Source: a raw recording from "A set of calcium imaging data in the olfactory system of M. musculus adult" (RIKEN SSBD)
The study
In vivo two-photon GCaMP imaging at several stages of the adult mouse olfactory system, comparing activity during nasal airflow (natural breathing, artificial sniffing or continuous flow) and during odors at several dilutions.

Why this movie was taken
It is one trial of a series on mechanosensory (airflow) responses, not selected for what it shows. It films olfactory sensory neuron cell bodies in the olfactory epithelium of a living mouse; the site and an unnamed odor are inferred from the folder name 'OE_odor'. GCaMP variant not recorded. Artificial sniffing, one cycle per 0.6 s (inferred). Stimulus times are not recorded; odor onset is put at about 49 s, inferred from sampled trials of the series. Both panels show the same 509 x 24 µm strip, 0.66 µm per pixel. Top: fluorescence in gray. Bottom: dF/F against the mean of 42-47 s, blurred: black no change, red +18%, yellow +48%, white +90% or more, blue -15%, cyan -30%. 282 frames, 0.106 s apart, each the mean of 3 scans, cover 30.0-59.8 s of a 60 s recording. There is no motion or bleaching correction, and airflow may move the tissue.

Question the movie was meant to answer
Does fluorescence in the sensory neuron cell bodies change during artificial sniffing or around the inferred odor time, and if so where and when?

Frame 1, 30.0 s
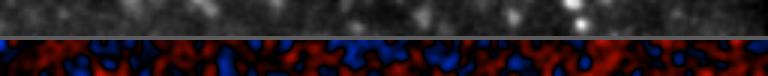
The olfactory sensory neurons are near rest here, with no cell or group standing out as active. Each is a bipolar cell: a dendrite carries cilia into the nasal mucus, and an axon runs to the olfactory bulb. The mature neuron usually expresses one odorant receptor type, so an odor should recruit a scattered subset of cells. In other work, receptor binding raises cAMP through Golf and adenylyl cyclase III, CNG channels admit calcium, a chloride current adds depolarization, and spikes open voltage-gated calcium channels in the soma, where GCaMP would report the rise. Some of these neurons also respond to pressure through the same cAMP pathway, so airflow alone might drive them. The experiment asks whether artificial sniffs, then odor, load these cell bodies with calcium.

A few somata, including a neighbouring pair, are much brighter than the dim packed cells around them. That probably reflects more GCaMP, higher resting calcium or better focus, and does not by itself mean firing. Against the later 42–47 s reference, dF/F is a mosaic of weak rises and falls that does not single out the bright cells, as expected from noise and slight tissue movement. One frame cannot reveal a sniff rhythm; slow somatic calcium and GCaMP decay may also blur 0.6 s cycles.

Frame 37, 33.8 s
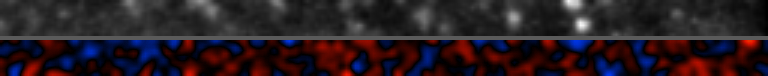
The sensory neurons stay near rest for these nearly four seconds, and no soma shows a calcium rise that builds or persists. The tissue itself moves with every artificial sniff: the bright neighbouring pair dims and recovers by roughly 8% either side of its mean once per 0.6 s. The lower cell's outline spreads as it dims, and soma-poor epithelium brightens slightly at the same phase. Somata slipping out of focus with each airflow pulse explain that opposite pairing better than calcium. The upper cell of the pair averages slightly below its 42–47 s level, but it lies at the edge of the strip, where a small tissue shift could cause this.

Sniffs therefore probably are reaching this epithelium, yet they do not progressively load these somata with calcium. In other work about half of bulb glomeruli respond to airflow alone (PMC13116878), so insensitivity of every cell here is not a safe conclusion; small influxes may be cleared within each cycle or masked by the movement. A steady sniff-driven elevation also present at 42–47 s would be cancelled by the reference.

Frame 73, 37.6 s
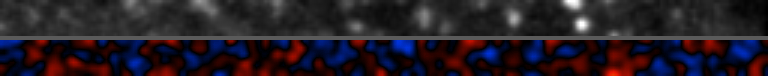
The sensory neurons stay near rest through 37.6 s, and the clearest change on any cell body is still the sniff-locked movement. The lower soma of the bright pair swings between about 10–15% above and 10% below its 42–47 s level within each 0.6 s cycle, for example reading high at 35.7–35.9, 36.4–36.5 and 37.0–37.1 s and low in between. Averaged over whole sniffs it is within about 3% of its 42–47 s level, so neither spontaneous nor airflow-driven spiking is adding lasting calcium there. Airflow nudging the soma through the focal plane is the likelier cause.

The rest of the population shows only shifting weak fluctuations, with no broad or accumulating sniff response. A calcium change locked to each sniff would share this period and could be hidden under the movement.

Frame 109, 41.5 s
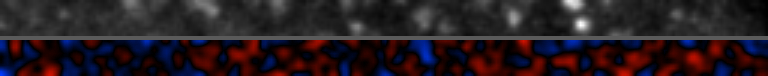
The sensory neurons remain near rest through 41.5 s, and no soma develops a calcium rise that builds and holds. Sniffing continues, as the 0.6 s rocking of the bright pair shows, but it is still not loading cell bodies with calcium to any degree this comparison can resolve.

The lower soma of the bright pair keeps swinging with each sniff, with no net change across the cycles. At 40.2 s a rise beside it adjoins a fall, as expected if the soma shifts slightly rather than changes its calcium. An elongated dimmer soma near the middle of the strip stays level on average, with no more than the surrounding flicker.

Probably most of these neurons are quiet, or their sniff-evoked influx is too small, too steady or too closely masked by the movement to show.

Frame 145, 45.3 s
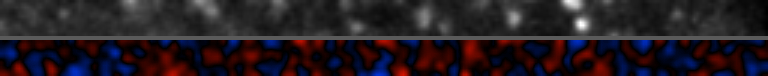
The sensory neurons stay near rest through 45.3 s, with no soma gaining calcium that outlasts the flicker between moments. Most of this stretch lies inside the 42–47 s reference, so dF/F is bound to average near zero over that window, and its lack of a trend is weak evidence. The raw fluorescence is the better test: averaged over whole sniffs, the bright pair and the dimmer scattered somata hold their places and brightness, so resting calcium probably is not drifting much. The dips in the lower soma of the pair, up to about 20%, fall on the 0.6 s sniff cycle and recover within it, as airflow-driven focus shifts would.

This stretch also sets the floor for judging odor. Weak rises and falls approaching 15% at single moments come and go even in dim epithelium with no distinct cell body, but averaged over one sniff they shrink to about 2%. A convincing odor response should therefore stay on a soma and outlast several sniffs; if it does, even 10% would be meaningful. Small sniff-locked calcium changes could still be hidden beneath the movement.

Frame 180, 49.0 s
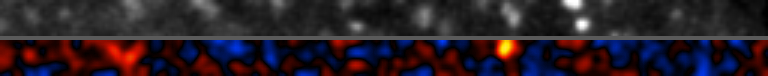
One sensory neuron begins to load calcium at about 48.5 s, close to the inferred odor onset. A previously indistinct cell body, about 9 µm from the mid-bright soma nearest the bright pair, rises above its resting flicker at 48.5–48.6 s, reaches roughly 20–25% dF/F by 48.7 s and about 50–60% by 49.0 s. It climbs across a large part of a sniff cycle and its established neighbour does not follow, so sniff-driven movement fits poorly.

A second, weaker rise begins about 0.3 s later, at 48.9 s, and reaches roughly 20% at 49.0 s. It spreads over some 30 µm of dim epithelium far from the first; it could be several faint cells, out-of-focus calcium or movement.

The bright pair keeps only its sniff-locked swing. Such scattered recruitment fits selective receptor activation followed by spiking and somatic calcium entry, but half a second cannot yet show that it persists, or separate odor from airflow or spontaneous firing.

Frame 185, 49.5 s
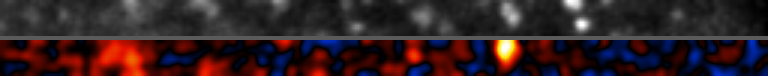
The sensory neuron that began to respond at about 48.5 s keeps loading calcium. Its soma climbs from roughly 50–60% to about 80–90% dF/F, while the soma touching it gains only a few percent, as light spilling over would give. At 49.2 s the bright pair dims, with the lower cell about 15% down, on the usual sniff phase; the responding cell stays high through it. That favours real calcium entry over a focus change.

The climb has now spanned more than one 0.6 s sniff without falling back, so entry probably outpaces clearance, with GCaMP smoothing any bursts of spikes. Odor activation of this cell's receptor is the likely cause given the timing, though airflow or spontaneous firing is not excluded.

The faint, roughly 30 µm region far from it rises to about 20–35%, its shape shifting. Weaker rises of about 15–20% appear from 49.1–49.2 s in two more places: beside the elongated mid-strip soma, and in dim epithelium about 50 µm from the distant region toward mid-strip. The bright pair and the epithelium beyond it stay near rest. If these rises last, more neurons are joining, but still a minority.

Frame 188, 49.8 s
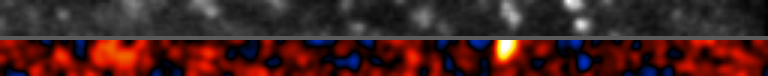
The responding sensory neuron holds its calcium load through 49.8 s, now about 1.3 s after its rise began, or roughly two sniffs. The core of its soma stays near 90% dF/F, where the scale saturates and would hide a further climb; raw fluorescence dips slightly around 49.8 s, as the bright pair dims too, so the movement probably accounts for it. Probably repeated spiking keeps calcium entering at least as fast as pumps and exchangers remove it, while slow GCaMP decay smooths the rest. The soma touching it still does not join in, as expected if the two express different receptors.

The faint, distant region also stays up at roughly 25–40%, with its strongest part wandering. That favours several dim or out-of-focus neurons over chance flicker, although no single soma can be resolved. The weak rise beside the mid-strip soma stays at about 20%.

At 49.8 s most of the packed epithelium abruptly reads slightly high while the lower bright soma dims. This is the opposite pairing that recurs with each sniff, so a focus shift explains it better than sudden population-wide firing.

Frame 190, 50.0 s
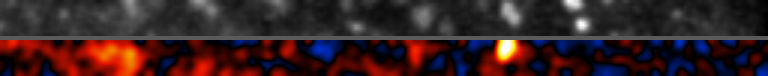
The responding sensory neuron keeps its calcium high, so its soma has now stayed elevated for about 1.5 s, or two to three sniffs. dF/F remains at the top of the scale, but raw fluorescence brightens by about a fifth from 49.8 to 50.0 s. Part of that gain is the soma returning to focus after the sniff; the rest suggests calcium is still accumulating, with entry exceeding clearance.

The weak rise across the packed epithelium at 49.8 s breaks up within about 0.2 s, while the lower bright soma regains its usual level. This completes one sniff-locked focus cycle and argues against population-wide firing, since GCaMP would not normally lose a real calcium signal so fast.

The distant, roughly 30 µm region survives that change and reaches about 30–40%, strongest on the side toward the responding cell. Several dim or out-of-focus neurons probably are gaining calcium there, though none is resolved. The rise beside the mid-strip soma also lasts, at roughly 20%. It has now outlasted a full sniff, so a weak response in a small or out-of-focus cell is likely.

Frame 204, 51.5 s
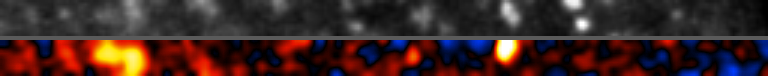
A second site of sensory neurons is now clearly loading calcium. The distant, dim region sharpens into two adjoining foci about 16 µm apart, which climb together from roughly 30–40% at 50.0 s to about 60–65% by 51.5 s. Faint raw fluorescence strengthens there too, so they are probably two or more dim or slightly out-of-focus somata.

The first responder is pinned at the top of the dF/F scale, but its raw fluorescence goes on climbing until about 51 s. Both sites therefore fill over some 2–3 s; the foci began about 0.3 s later and lag further as they climb, perhaps because their receptors bind the odor more weakly or because out-of-focus background dilutes the signal. Such gradual filling over several sniffs suggests that each cycle adds calcium faster than the soma clears it.

Weaker neurons join. The rise beside the mid-strip soma holds at about 25–30%, and dim sites about 50 and 100 µm from the nearer focus toward mid-strip, and about 30 µm beyond the farther one, stay up by roughly 10–25%. The lower bright soma dips at 50.6 s with the sniff rhythm, while the responding sites stay high. Sustained, scattered recruitment favours odor, though airflow is not excluded.

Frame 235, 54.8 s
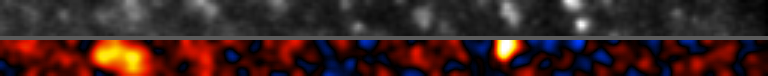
The responding sensory neurons reach their calcium peak and begin to ease. The first responder stays at the top of the dF/F scale, but its raw fluorescence levels off from about 51 s, peaks near 52.7 s and falls to about 80% of that peak gain by 54.8 s. The two distant foci peak at roughly 65–70% around 52.5–53 s, then slip to about 50% by 54.8 s.

Clearance now exceeds entry. This could reflect adaptation, since in other work calcium–calmodulin feedback inhibits the transduction channels (PMC7198493), but less odor reaching the cilia could also explain it. A focus change is unlikely, because the bright pair shows no matching loss over the sniff cycle.

The weak site beside the mid-strip soma falls further, from about 27% to 17%, while dim cells at the strip's edge about 40 µm from the nearer focus are still slowly gaining, so the neurons differ in time course. The bright pair and the epithelium beyond it do not join, so recruitment stays partial. The lower bright soma swings with each sniff but does not rise overall. The first responder shows a matching swing of about 5%, which movement can explain.

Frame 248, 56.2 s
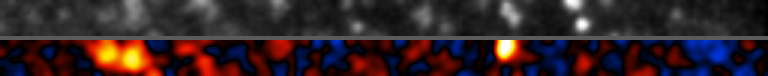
The responding sensory neurons go on losing calcium slowly through 56.2 s. The first responder still reads near the top of the dF/F scale, but its raw fluorescence slips from about 80% to about 72% of its peak gain, now nearly 8 s after its rise. The focus nearer to it also eases, while the farther one holds; both fluctuate between roughly 50% and 60%. Transduction and spiking probably continue, since the decline is gradual, but entry now runs a little below clearance, as expected if the cells adapt or odor thins. The responders show at most a weak 0.6 s swing in step with the bright pair, which movement can explain.

Dim somata roughly 50 µm from the nearer distant focus, toward mid-strip, stay about 15–20% up and have done so for seven seconds, so they are a genuine weak response. The rise beside the mid-strip soma has faded to about half its peak, sooner than at the other sites. A dip of about 15% in soma-poor epithelium appears only at 56.2 s, so it is not evidence of inhibition.

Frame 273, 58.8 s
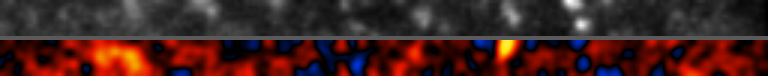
The responding sensory neurons are clearly losing calcium about 10 s, or some seventeen sniffs, after the first rise. The two distant foci slip from roughly 50–60% at 56.2 s to about 40–45% at 58.4–58.8 s. The first responder's dF/F only now leaves the top of the scale, but its raw fluorescence declines throughout, from about 72% to about half of its peak gain. Clearance is outrunning entry as transduction adapts or odor declines; a fall this gradual, over several seconds, probably tracks calcium itself rather than GCaMP decay alone.

Movement adds only a ripple to that trend. At 58.8 s the lower bright soma dims while the packed epithelium reads high, and at 58.0 s the reverse occurs; these are opposite phases of the sniff cycle. The sharp dip of the first responder at 58.8 s is partly that ripple, whereas the slower loss is not, since the bright pair does not lose brightness over whole cycles.

The weak site beside the mid-strip soma has fallen most of the way to rest, while weaker cells nearer the foci stay slightly raised. No new soma clearly joins.

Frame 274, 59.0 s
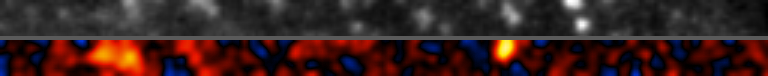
The two responding sites still hold raised calcium at 59.0 s, and the sharp part of the first responder's drop at 58.8 s was sniff-driven movement. As the lower bright soma regains its usual level and the packed epithelium falls back toward rest, the first responder recovers to very roughly 65–75%. It still sits at about half of its peak gain in raw fluorescence, so net calcium clearance remains the better reading of the slower decline. The distant foci read about 40–50%, also below their peak.

The patch of about 30% beside the mid-strip soma fades within 0.1–0.2 s. Somatic calcium and GCaMP would not normally clear that quickly, so this flicker is focus change or noise; the weak response at that place had already mostly faded over the preceding seconds. No new neuron joins.

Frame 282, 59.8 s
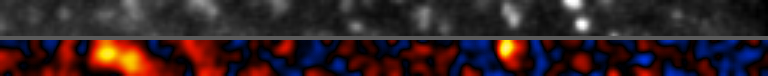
The recording ends with both responding sites still loaded with calcium but well below their peaks. The first responder reads near 75–80% dF/F at 59.2–59.3 s and about 60% afterward, rising and falling with the bright pair on the sniff cycle; averaged over sniffs, its raw fluorescence keeps slightly under half of its peak gain. The two distant foci average about 40–45%, roughly 60% of theirs, and the last moments reading 50% or more do not make a trend. Clearance has therefore outpaced entry for several seconds, through adaptation or waning odor.

A dim soma beyond the distant foci flickers up at 59.5 s, on top of a weak rise it has held since the others responded.

Over the recording, sniffing alone rocked the tissue every 0.6 s but produced no convincing somatic response. A minority of neurons, two strong sites and about five weaker ones, rose from 48.5–50 s and stayed raised for different times. In two further trials of the same field, the same sites rise at the same moment, so a timed stimulus is far likelier than spontaneous firing. Odor is the best candidate, although unrecorded stimulus times leave an airflow change possible.

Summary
Olfactory sensory neurons turn odor binding into cAMP signalling, depolarization and spikes, and calcium entering the soma is what GCaMP reports here. From 30 to about 48.4 s the neurons stayed near rest. Each 0.6 s sniff rocked the tissue, so the bright pair dimmed and recovered by about 8% either side of its mean, but sniffing did not progressively load any soma with calcium. From about 48.5 s one previously indistinct cell rose, reaching 50–60% dF/F at 49.0 s and the top of the scale by 49.8 s; raw fluorescence shows it climbing on to about 51 s and peaking near 52.7 s, probably at about 125–130%. About 250 µm away, two adjoining foci, probably dim or slightly out-of-focus neurons, rose from 48.9 s to about 65–70% near 53 s. About five weaker sites joined at roughly 10–30%, mostly near the foci. All but the slowest then eased: by 59.8 s the first cell kept just under half of its peak gain, the foci about 60%, and a weak site beside the mid-strip soma about a fifth. The bright pair and the epithelium beyond it did not respond, consistent with receptor-selective recruitment.

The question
Largely answered. Around the inferred odor time, fluorescence clearly rises at two strong sites, one soma from about 48.5 s and a distant pair of foci from 48.9 s, and more weakly at about five others. The strong sites peak around 52–53 s and decline, still raised at the end. The 45.3 s frame shows none; 49.8, 51.5 and 59.8 s show their growth and easing. In two further trials of the same field, the same sites rise and fall at the same times, so spontaneous firing is very unlikely. Odor is the likeliest cause, but onset was not recorded and a change in airflow at that moment is not excluded. For sniffing alone, the only rhythm from 30 to 48.4 s looks like movement: somata dim as soma-poor epithelium brightens. The 42–47 s reference would cancel a steady elevation, and movement could mask small sniff-locked calcium changes.

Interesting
Responding sites differ in time course. The first soma starts about 0.3 s before the foci; the weak site beside the mid-strip soma peaks near 51 s and fades early, while dim cells about 40 µm from the foci rise until about 55 s and hold. Each pattern repeats across the three trials, so confidence in the differences is good. The cause is uncertain: receptor affinity, adaptation or out-of-focus light. Repeating the odor at several dilutions, with z-stacks, would separate these.

The first responder was indistinct at rest, while the soma touching it and the bright pair stayed silent. Resting brightness may reflect GCaMP level or cell health more than responsiveness. The contrast is clear, its meaning a guess. An odor panel plus forskolin, to drive cAMP directly, would show whether silent cells can signal.

The dF/F scale made the first cell look like a plateau, yet its calcium signal halved over about six seconds while sniffing continued. This may be adaptation through calcium–calmodulin feedback on the transduction channels (PMC7198493), or the odor ending. Known odor durations, a faster indicator and spike recordings would tell these apart.

